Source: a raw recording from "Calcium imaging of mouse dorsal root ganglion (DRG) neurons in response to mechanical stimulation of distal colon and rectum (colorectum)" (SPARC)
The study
The authors keep DRGs (T12 to S1) connected to the colorectum ex vivo, stimulate the colorectum mechanically (distension, mucosal shear) and then chemically, and image sensory neurons to characterize colorectal afferents and where they lie.

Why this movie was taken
It is one of many recordings in the collection, not chosen for its content, and may be uneventful. It shows the L6 DRG of a female mouse (20200608, 19.5 weeks, zymosan group). The stimulus, read from the file name, is fluid flow along the colorectal lining; onset times are not recorded. VGLUT2 sensory neurons express GCaMP6f (brighter when calcium rises); widefield. Only a small share of a ganglion's neurons serve the colon. Top: fluorescence as deposited, reduced in size. Bottom: same field, aligned, each spot's rise over its baseline relative to its surroundings (black none, white 5%), lightly smoothed in space and time. It hides field-wide changes; focus shifts, movement or drifting debris can also light it up, and rings or crescents when tissue shifts are probably dust. 175 frames over about 35 s (timed from this mouse's other recordings), one in 12 of 2100 kept, so brief events can be missed. Scale not recorded.

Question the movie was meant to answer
Do any neurons in this ganglion change their calcium signal during mucosal shear, and if so which, when and for how long?

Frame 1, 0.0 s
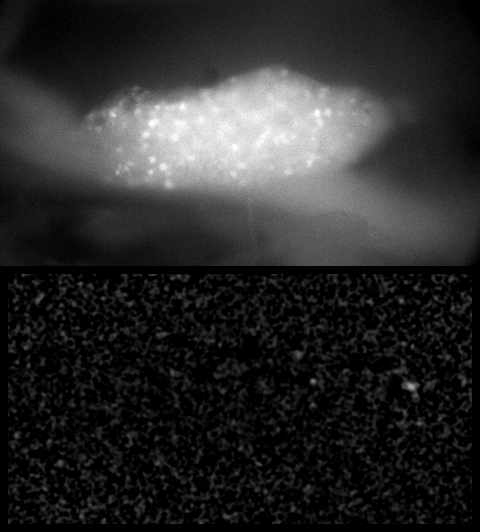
The L6 dorsal root ganglion holds the cell bodies of sensory neurons whose peripheral axons reach the body's tissues, including the colorectum, and whose central axons enter the spinal cord. Here it forms a bright swelling in continuity with paler nerve or root tissue at either side. Fluid flow should deform mechanosensitive endings in the colorectal lining. If they fire, spikes reaching a soma open voltage-gated calcium channels, and GCaMP6f in that VGLUT2 neuron brightens, then fades over roughly a second or more as calcium is cleared. Only a few colon-serving neurons would be expected to respond; zymosan, known to sensitize colorectal afferents in other work, might make them more excitable.

At the start, the ganglion looks mostly quiet. The scattered bright somata mainly reflect resting calcium, reporter level and focal depth, so brightness alone does not identify active cells, and the haze is probably light from deeper neurons. The rise map shows a few faint, soma-sized spots in the half of the ganglion toward its tapered end, one beside a cluster of bright cells; these could be neurons with slightly raised calcium. The strongest patch lies just beyond that tip, in dim tissue with no clear soma, so movement or debris is more likely there. With stimulus onset unknown, none can yet be tied to shear.

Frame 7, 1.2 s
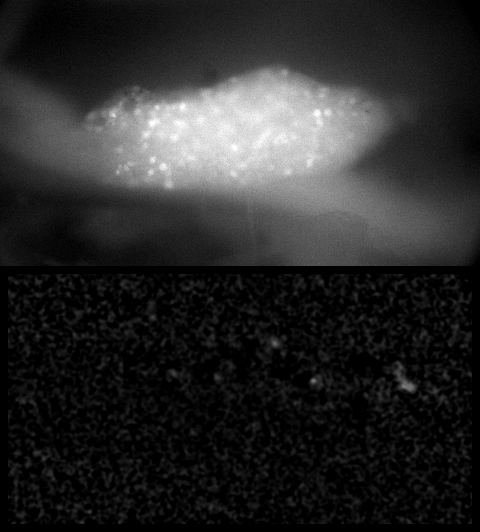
Two candidate neurons near the ganglion's convex margin change separately, which fits small, independent calcium transients better than a shared response. The spot already raised at the start holds for most of a second, then fades almost completely by 1.2 s, a decline compatible with calcium clearance and GCaMP6f unbinding. Its neighbour, closer to the crest, emerges gradually and is now the stronger. Both are visible together midway, so this is not one particle drifting between them. Rises of only a few percent could reflect a few spikes or signal diluted by out-of-focus light, though local tissue motion is not excluded.

A third spot, beside the bright cell cluster, stays raised throughout; it could be a neuron with sustained calcium, or slight movement of a bright soma. The patch beyond the tapered tip stretches into a bent strip, strengthening the case for moving tissue or debris. Most somata stay quiet, and none of these changes can yet be tied to shear.

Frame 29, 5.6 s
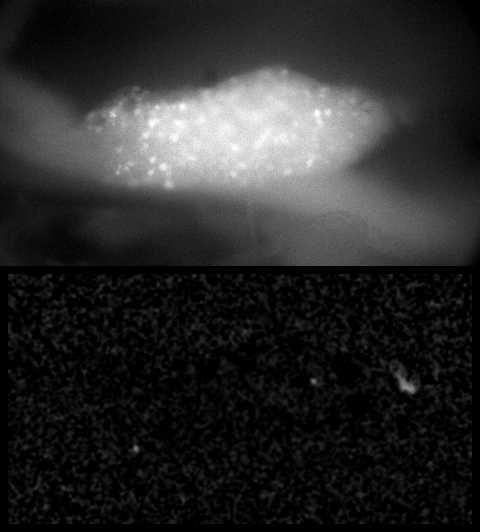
A neuron at the ganglion's lower margin, in the half away from the tapered tip, probably fires a train of spikes. A compact, soma-sized rise appears there from about 3.4 s, climbs for more than a second to a peak near 5 s and is weaker but still clear at 5.6 s. In other DRG recordings a single spike lifts GCaMP6f within about 0.2 s [PMC6513768], so this slow climb suggests repeated spikes adding up before clearance takes over. The lack of any similar change in neighbouring somata argues against a local tissue shift. It is the best candidate so far, but shear-evoked and spontaneous firing cannot be separated without the onset time.

The neuron near the crest is almost back to baseline by about 2.4 s, supporting a short transient, and the first neighbour on its tip-ward side flickers briefly at 2.2–2.4 s. The spot beside the bright cluster stays nearly constant, which suits steady raised calcium or a slightly displaced bright soma better than discrete bursts.

Beyond the tip, the strip flares at 2.0–2.6 s and again at 4.8 s, changing shape with dark flanks, so it is probably loose tissue moving, perhaps in bath flow.

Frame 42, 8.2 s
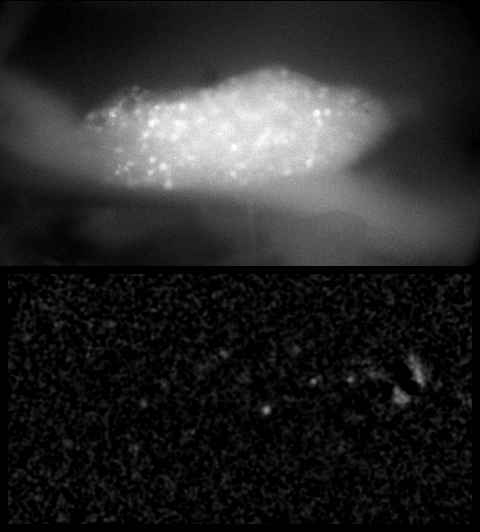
The ganglion changes from isolated signals to several soma-sized rises at once, as expected if several neurons begin firing together. From 8.0 to 8.2 s the strongest lies in the middle of the ganglion, where nothing stood out at 7.8 s. A second new soma lights between the bright cluster and the tapered tip, separate from the steady spot on the cluster's other side, and fainter rises appear at the convex margin and in the opposite half. A shared shear input could recruit several afferents in this way. The strip beyond the tip splits around a dark gap at the same moment, but the ganglion itself shifts by only a few percent of a soma's width, so sideways movement is a weak explanation for compact rises so far apart. A focus change is less easily excluded.

The lower-margin neuron weakens by 7.4 s, recovers slightly at 7.8 s and fades again by 8.2 s. The slow fade supports calcium clearance; the short return may be a few more spikes or noise. Just inside the convex margin, another soma rises weakly for under a second around 7.2 s. The older spot beside the bright cluster barely changes, so it still shows no discrete burst.

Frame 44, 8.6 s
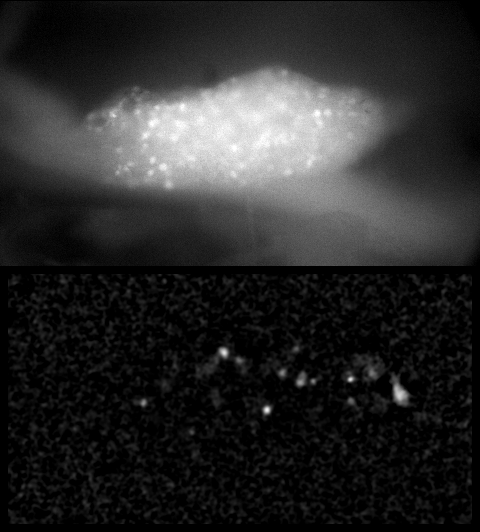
Several neurons load calcium almost together. The one in the middle of the ganglion and one between the bright cluster and the tapered tip lead, and one at the convex margin, on the slope away from the tip, follows within about 0.4 s. All stay in place and brighten stepwise from 8.2 to 8.6 s, as expected if spikes keep admitting calcium faster than the soma clears it. Smaller rises build beside the convex-margin neuron, between crest and cluster, below the cluster and in one soma of the opposite half. Shear could drive such near-synchronous recruitment, but its onset remains unknown.

Movement is real beyond the tip, where the outer strip vanishes while the inner patch peaks at 8.4 s and then weakens, and diffuse haze appears inside the tip. The ganglion itself hardly shifts, the central soma keeps rising as that patch weakens, and many bright somata in the far half show no rise. Tissue shift therefore fits the compact rises poorly. The haze near the tip is less secure, because displaced tissue or deeper neurons could produce it.

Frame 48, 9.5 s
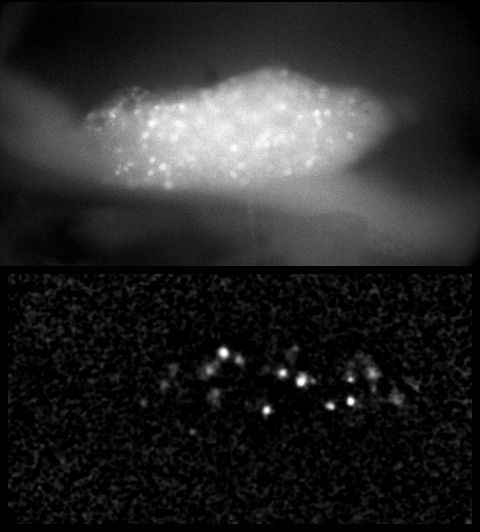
The ganglion now holds a group of about nine neurons with raised calcium, most of them recruited within less than a second. Each then follows its own schedule. The central neuron holds its rise through 9.5 s with little further growth, probably because continued spiking balances clearance, and the soma between cluster and tip is already on a plateau. The convex-margin neuron levels off at a high level while two close neighbours fill in beside it, and two somata between the crest and the bright cluster keep strengthening. On the lower-margin side of the cluster, a soma toward the tip goes from faint at 8.6 s to among the strongest, and a neighbour joins last, at about 9.3 s. Both also stand out more in the raw fluorescence.

This weakens the movement explanation further: the patch beyond the tip vanishes at 8.9 s, returns at 9.3 s and fades again while these somata stay raised. The broad haze inside the tip may still be displaced tissue or deeper neurons. The faint spot in the opposite half weakens, and most somata there stay quiet, so the response is selective. A shared shear input, reaching afferents with different thresholds or receptive fields, could produce a common start with a short stagger, but the onset is unknown.

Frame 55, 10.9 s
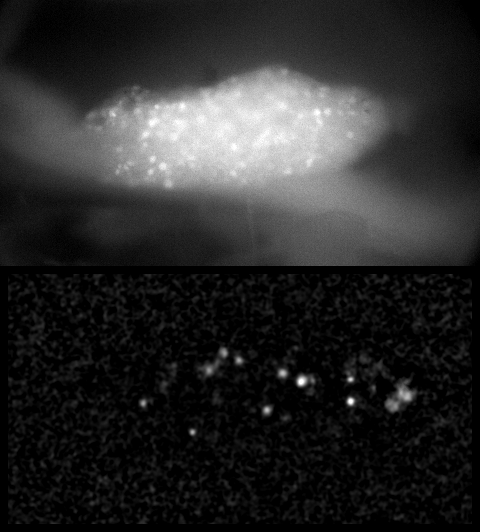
The recruited neurons now part ways: some clear their calcium while others stay loaded, so the group response is breaking up cell by cell. The late-joining neighbour on the lower-margin side of the bright cluster fades first, almost gone by 10.5 s and dimmer in the raw fluorescence too, giving it a transient of under 2 s. The convex-margin neuron holds until 10.1 s, then drops to about half its rise without reaching baseline, and the central neuron declines more gradually; both fit firing that slows while calcium is cleared. The stronger soma between crest and cluster stays bright, as slowly adapting afferents might under continuing shear. The one below the cluster is still among the strongest but has begun to decline.

In the opposite half, the soma already faintly raised at 8.6 s strengthens again and a second small soma rises slowly, so recruitment extends beyond the main group, though both remain weak.

Tissue beyond the tip flares at 10.1 s, fades, and flares again at 10.9 s without matching pulses in the somata, further separating their signals from that movement.

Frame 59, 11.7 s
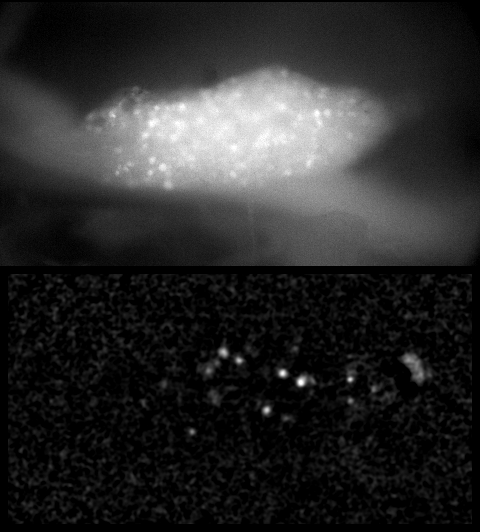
The neuron below the bright cluster is clearing its calcium, probably because its firing has slowed sharply or stopped. Its rise falls smoothly from one of the strongest at 10.9 s to about a third of its peak at 11.7 s, and its soma dims in the raw fluorescence too. Its first bout therefore lasted about 3 s. The equally tip-ward soma between cluster and tip stays steady, so a local tissue shift is an unlikely cause.

In the opposite half, the small soma farthest from the tip loses more than half its rise and the other weakens, so neither is as persistent as it seemed. The stronger soma between crest and cluster stays bright while its neighbour strengthens, probably because continued spiking still supplies calcium. Staggered endings could reflect different adaptation to shear, though spontaneous firing remains possible.

Beyond the tip, the patch peaks at 11.1 s, breaks up and reappears farther out beside a dark gap, which again fits moving tissue or debris.

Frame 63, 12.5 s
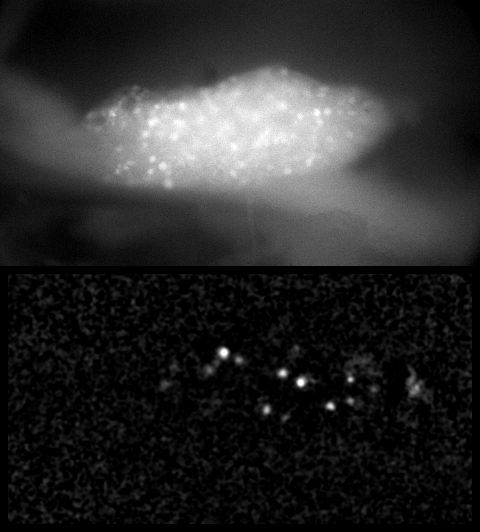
Calcium is rising again in some neurons while others clear it, so the response continues as overlapping bursts rather than ending. The convex-margin neuron, which had dropped by half after 10.1 s, climbs from 11.7 s and is among the strongest by 12.3 s, probably because faster spiking admits calcium faster than it is removed. Its close neighbour toward the crest weakens slightly over the same interval, so a shared edge shift fits poorly.

Below the bright cluster, the soma on the side nearer the ganglion's middle goes from near baseline at 11.9 s to strong at 12.5 s. It lies where the late joiner of 9.3 s lay, so the same neuron is probably firing a second burst. The neuron beside it, previously clearing, rises only slightly. The stronger soma between crest and cluster stays bright, while the remaining small soma in the opposite half returns to baseline.

The patch beyond the tip thins and breaks up as these somata brighten, so its movement probably does not drive them. Repeated bursts could reflect pulsatile flow or spontaneous firing.

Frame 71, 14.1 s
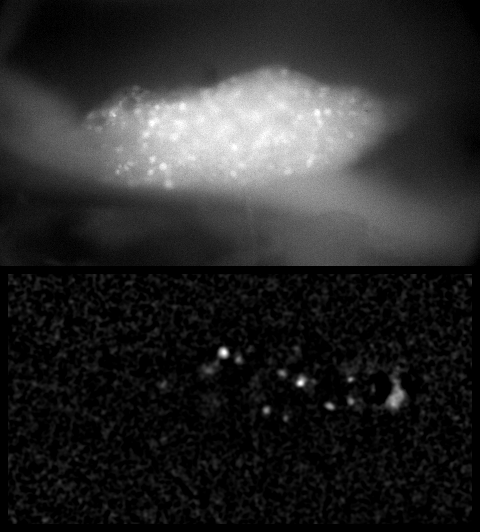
Calcium clearance now outweighs entry in many of the active neurons, so the group response is waning, though still cell by cell. The soma below the bright cluster, on the side nearer the ganglion's middle, holds its burst until about 13.4 s, then drops to roughly two-thirds of its peak and stays there at 14.1 s, probably because slower spiking still supplies calcium. The weaker neuron between crest and cluster fades gradually, and the central one also declines. Their stronger neighbour stays loaded for most of the interval and only begins to dim at 14.1 s, which suits sustained, slowly adapting firing.

The convex-margin neuron dips at 13.1–13.3 s and recovers by 13.9 s, probably a short slowing of spiking. Most other somata keep falling through that recovery, which argues against one shared drive.

The tip-ward neuron below the cluster, near baseline at 13.3 s, also returns from 13.9 s. Tissue beyond the tip shifts inward then and flares beside a dark gap, so this rise is less secure, although the ganglion itself does not shift measurably.

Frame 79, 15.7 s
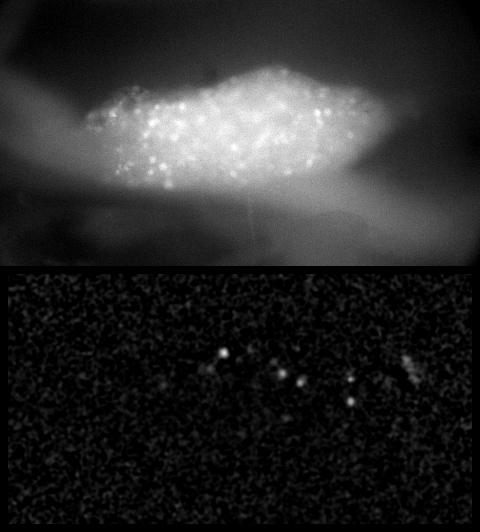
Activity is narrowing to fewer neurons, with clearance finishing in some somata while others are still being driven. The central neuron, loaded since 8.2 s, returns to baseline by about 15.1 s, giving a response of roughly 7 s. The soma below the bright cluster nearer the ganglion's middle also finishes clearing by then, and the one beside the convex-margin neuron toward the crest fades. The convex-margin neuron stays high, so it is probably still spiking.

Between crest and cluster, the long-active neuron declines slowly while its weaker neighbour regains calcium and matches it by 15.7 s. Such opposite changes in adjacent somata fit independent firing better than a tissue shift.

The tip-ward neuron below the cluster strengthens from 14.9 to 15.7 s, after the patch beyond the tip has flared at 14.3 s and moved outward. This makes its returning rise, doubted in the previous note, more likely a second burst. Continuing shear or spontaneous firing could sustain these cells.

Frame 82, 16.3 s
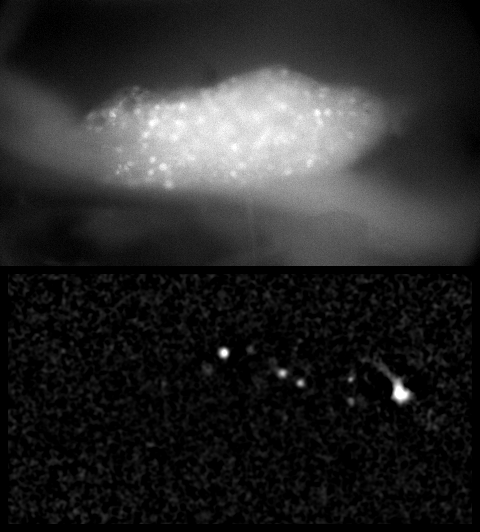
The convex-margin neuron is still being driven: its calcium climbs back to its strongest level over this interval, probably because spiking admits calcium faster than the soma clears it. Between crest and cluster, the soma nearer the crest also gains calcium, while the long-active one on the cluster side stays about level. The former is now the stronger of the two, reversing their earlier order, so their firing remains independent.

The tip-ward neuron below the cluster holds until 15.9 s, then falls to a faint rise by 16.3 s. This fits a lapse in its firing, but the fall coincides with a large disturbance at the tip, which could lower its signal relative to its surroundings. The soma between cluster and tip changes less, so clearance remains the better guess.

The disturbance itself is probably displaced tissue or debris, although its round head and thin tail mimic a soma with an axon. It appears beside the outer patch at 15.9 s, then replaces it with a far stronger, dark-flanked signal against the tip, as expected of material swinging inward.

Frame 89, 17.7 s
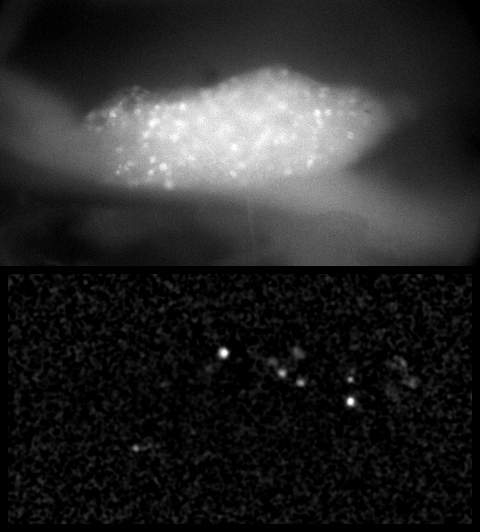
The tip-ward neuron below the bright cluster fires again, probably its strongest burst since about 10 s. Its calcium turns upward by 16.7 s, climbs steadily to a high level by 17.3 s and holds there to 17.7 s, while its soma brightens in the raw fluorescence. The disturbance at the tip subsides, flares again at 17.3 s and nearly vanishes without a matching dip or pulse in this soma. That weakens the idea that it masked the neuron's signal at 16.3 s, so the earlier fall was more likely a short pause in spiking.

The convex-margin neuron stays loaded. Between crest and cluster, the soma nearer the crest peaks around 16.7 s and then loses some calcium, while the long-active one on the cluster side holds a lower, nearly constant level. Near that pair, two weak, diffuse rises grow toward the margin from 17.3 s, possibly slightly deeper cells; the stronger lies where a spot on the tip-ward side of the crest was raised at the start. A faint rise also appears at the lower margin of the opposite half, at the site of the neuron active near 4–8 s. Shear or spontaneous firing could drive this renewed, staggered activity.

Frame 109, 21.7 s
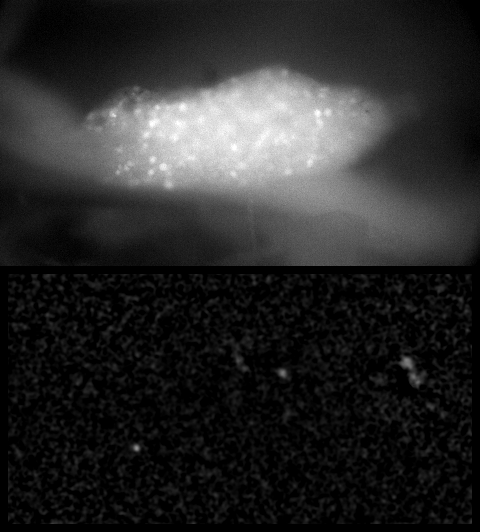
The group response is now largely shutting down, as calcium clearance outpaces entry in most active neurons. The tip-ward neuron below the bright cluster loses its strong rise first, nearing baseline by 19.1 s, and its soma has dimmed in the raw fluorescence. The soma between cluster and tip, loaded since about 8 s, falls over the same second, ending a bout of about 11 s. The convex-margin neuron fades more slowly and is nearly gone by 20.9 s; it had dipped and recovered but never reached baseline since about 8.4 s. Such closely timed endings could mean that shear stopped or the endings adapted, but chance pauses in spontaneous firing remain possible.

The decline is not universal. On the tip-ward side of the crest, the diffuse rise grows to a peak near 18.5 s and fades by about 20.3 s, probably a separate burst of some 3 s. Between crest and cluster, the soma nearer the crest falls to a weak rise at 20.3 s, then regains calcium, while its neighbour clears.

In the opposite half, the lower-margin neuron strengthens and stays loaded, so it probably keeps firing. Beyond the tip, tissue flares at 18.3 and 21.7 s without driving these changes.

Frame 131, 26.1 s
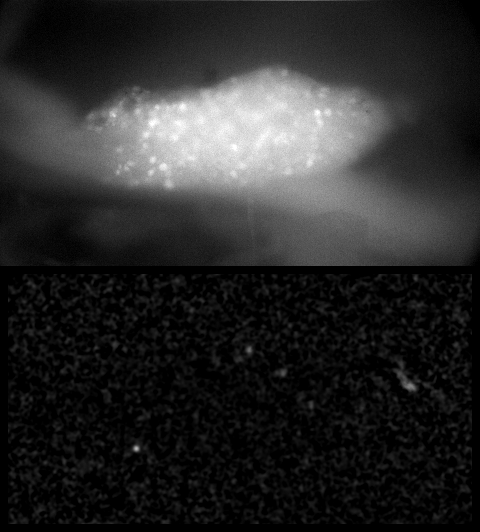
The ganglion stays in a low-activity state, with one neuron steadily loaded and a few others firing weakly. The lower-margin neuron in the half away from the tip dips at 22.5 s, recovers by 23.1 s and is still nearly at its highest at 26.1 s. It has now been raised for over 8 s, so repeated spiking probably keeps replacing the calcium it clears, as a slowly adapting afferent or a spontaneously active cell would do.

At the convex margin, a diffuse streak gives way from 23.1 s to a compact spot that strengthens to about 25.6 s and weakens by 26.1 s. This fits a burst in a margin soma closer to the crest than the earlier convex-margin neuron, which stays near baseline. The soma between crest and cluster, on the crest side, weakens to about two-thirds by 23.1 s, recovers at 24.7 s and weakens again without reaching baseline, suggesting irregular but continuing spikes.

Tissue beyond the tip flares most at 23.1–23.9 s, while that neuron is dim, so movement does not explain its signal. With most of the earlier group silent, shear may have ended or the endings adapted.

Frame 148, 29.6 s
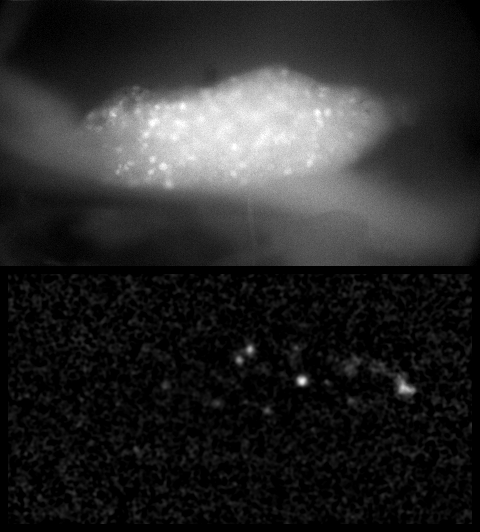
The ganglion leaves its low-activity state as a smaller second round of recruitment begins. Between crest and cluster, the cluster-side soma goes from near baseline at 28.2 s to one of the brightest rises by 29.0 s and is still bright at 29.6 s. It lies where the soma that cleared by about 21 s lay, so that neuron is probably firing a new bout. The soma nearer the crest has meanwhile faded by about 28 s, ending a rise that had persisted at varying strength since 8.4 s, so the two still act independently.

At the convex margin, the soma closer to the crest loads calcium gradually from about 26.6 s, and a close neighbour, weakly raised before, strengthens by 29.6 s. A weak rise also returns at the site of the central neuron from 28.8 s. The lower-margin neuron in the opposite half falls by about half between 27 and 28.2 s and lingers as a faint rise, so its long bout is ending slowly.

Tissue beyond the tip nearly disperses at 29.0 s, just as the strongest soma appears, so movement is an unlikely cause; the new haze inside the tip is less secure. Renewed activity weakens the idea that shear had ended or the endings had adapted, though spontaneous firing remains possible.

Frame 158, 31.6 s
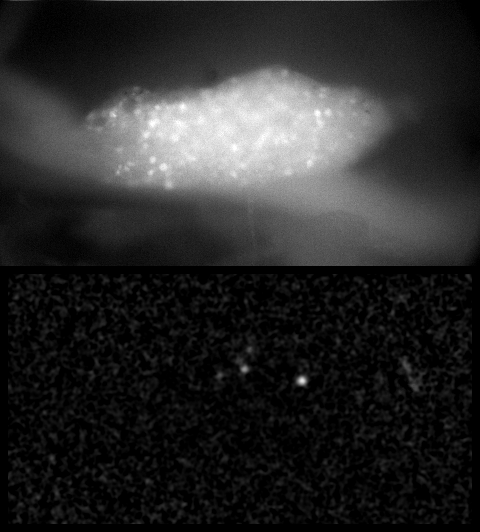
Calcium entry is now concentrated in one strongly driven neuron, while most of the cells that had just joined clear theirs. The soma between crest and cluster stays loaded in place for the whole interval, weakening slightly at 30.6–31.2 s and recovering by 31.6 s. It has been raised for more than 2.5 s, so spiking probably continues, perhaps with a brief slowing.

At the convex margin, the close pair declines from 30.6 s and only a faint trace remains. A different soma just inside them emerges around 31.0–31.2 s and is clearly raised by 31.6 s, probably a newly recruited neuron, though a small shift at this edge could contribute. The weak rises in the middle of the ganglion and the haze inside the tip also fade, so this second round stays brief and small.

Tissue beyond the tip flares from 30.0 to 31.2 s, then collapses just as the persistent soma recovers, further separating that signal from movement. Shear and spontaneous firing remain indistinguishable.

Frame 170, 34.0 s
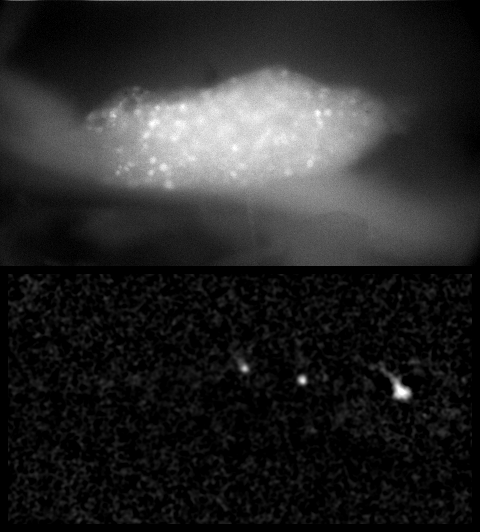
The ganglion's remaining activity is carried mainly by two somata that keep calcium raised. The one between crest and cluster has now been loaded for about 5 s; it weakens a little around 32.8 s but stays compact and in place, so continued spiking probably balances clearance, as in a slowly adapting or tonically active neuron. The soma just inside the convex margin dips at 32.0 s, stays modest to 33.2 s and recovers by 34.0 s, perhaps firing intermittently. Its fainter neighbours fade by about 33 s, and one returns weakly as a diffuse streak at 34.0 s, so recruitment hardly spreads.

Beyond the tip, tissue gathers from 32.4 s into a dark-flanked head and thin tail, brightest at 33.6–34.0 s. It resembles the shape at 16.3 s, which suits loose, tethered material swinging back to a similar position better than a neuron firing. The stronger soma does not follow it. The margin soma's recovery coincides with it, but the ganglion itself does not shift measurably, so movement is a weak explanation there. Neither soma can be tied to shear.

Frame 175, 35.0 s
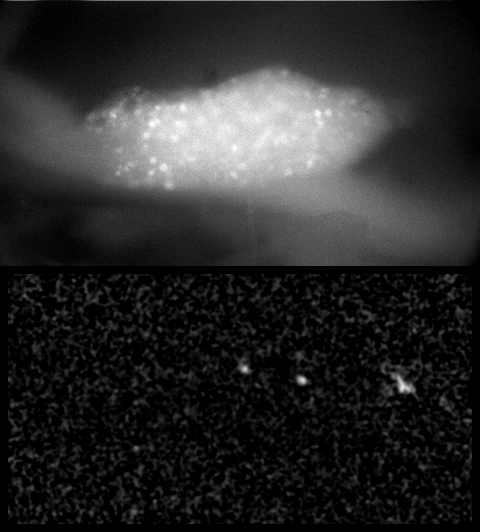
The recording ends with the same two neurons still holding raised calcium, so spiking probably continues in both. The soma between crest and cluster, loaded for about 6 s, stays in place and looks only slightly weaker at 35.0 s, when noise across the map also rises, so clearance is not established. The soma just inside the convex margin also persists, while the diffuse streak beside it fades. At the site of the lower-margin neuron in the opposite half, a faint rise returns in the last moments, too brief to judge.

Beyond the tip, the head and tail shrink and break up from 34.6 s, as expected of loose tissue swinging away. The margin soma does not fade with them, which further weakens movement as a cause of its recovery.

Overall, a small set of neurons, mostly between the middle of the ganglion and the tip, began firing almost together at 8.0–9.3 s and stopped separately, in bouts from under 2 s to nearly 20 s. The common start suggests a shared drive such as shear; the later, scattered bouts could be continuing responses or spontaneous firing, perhaps sensitized by zymosan.

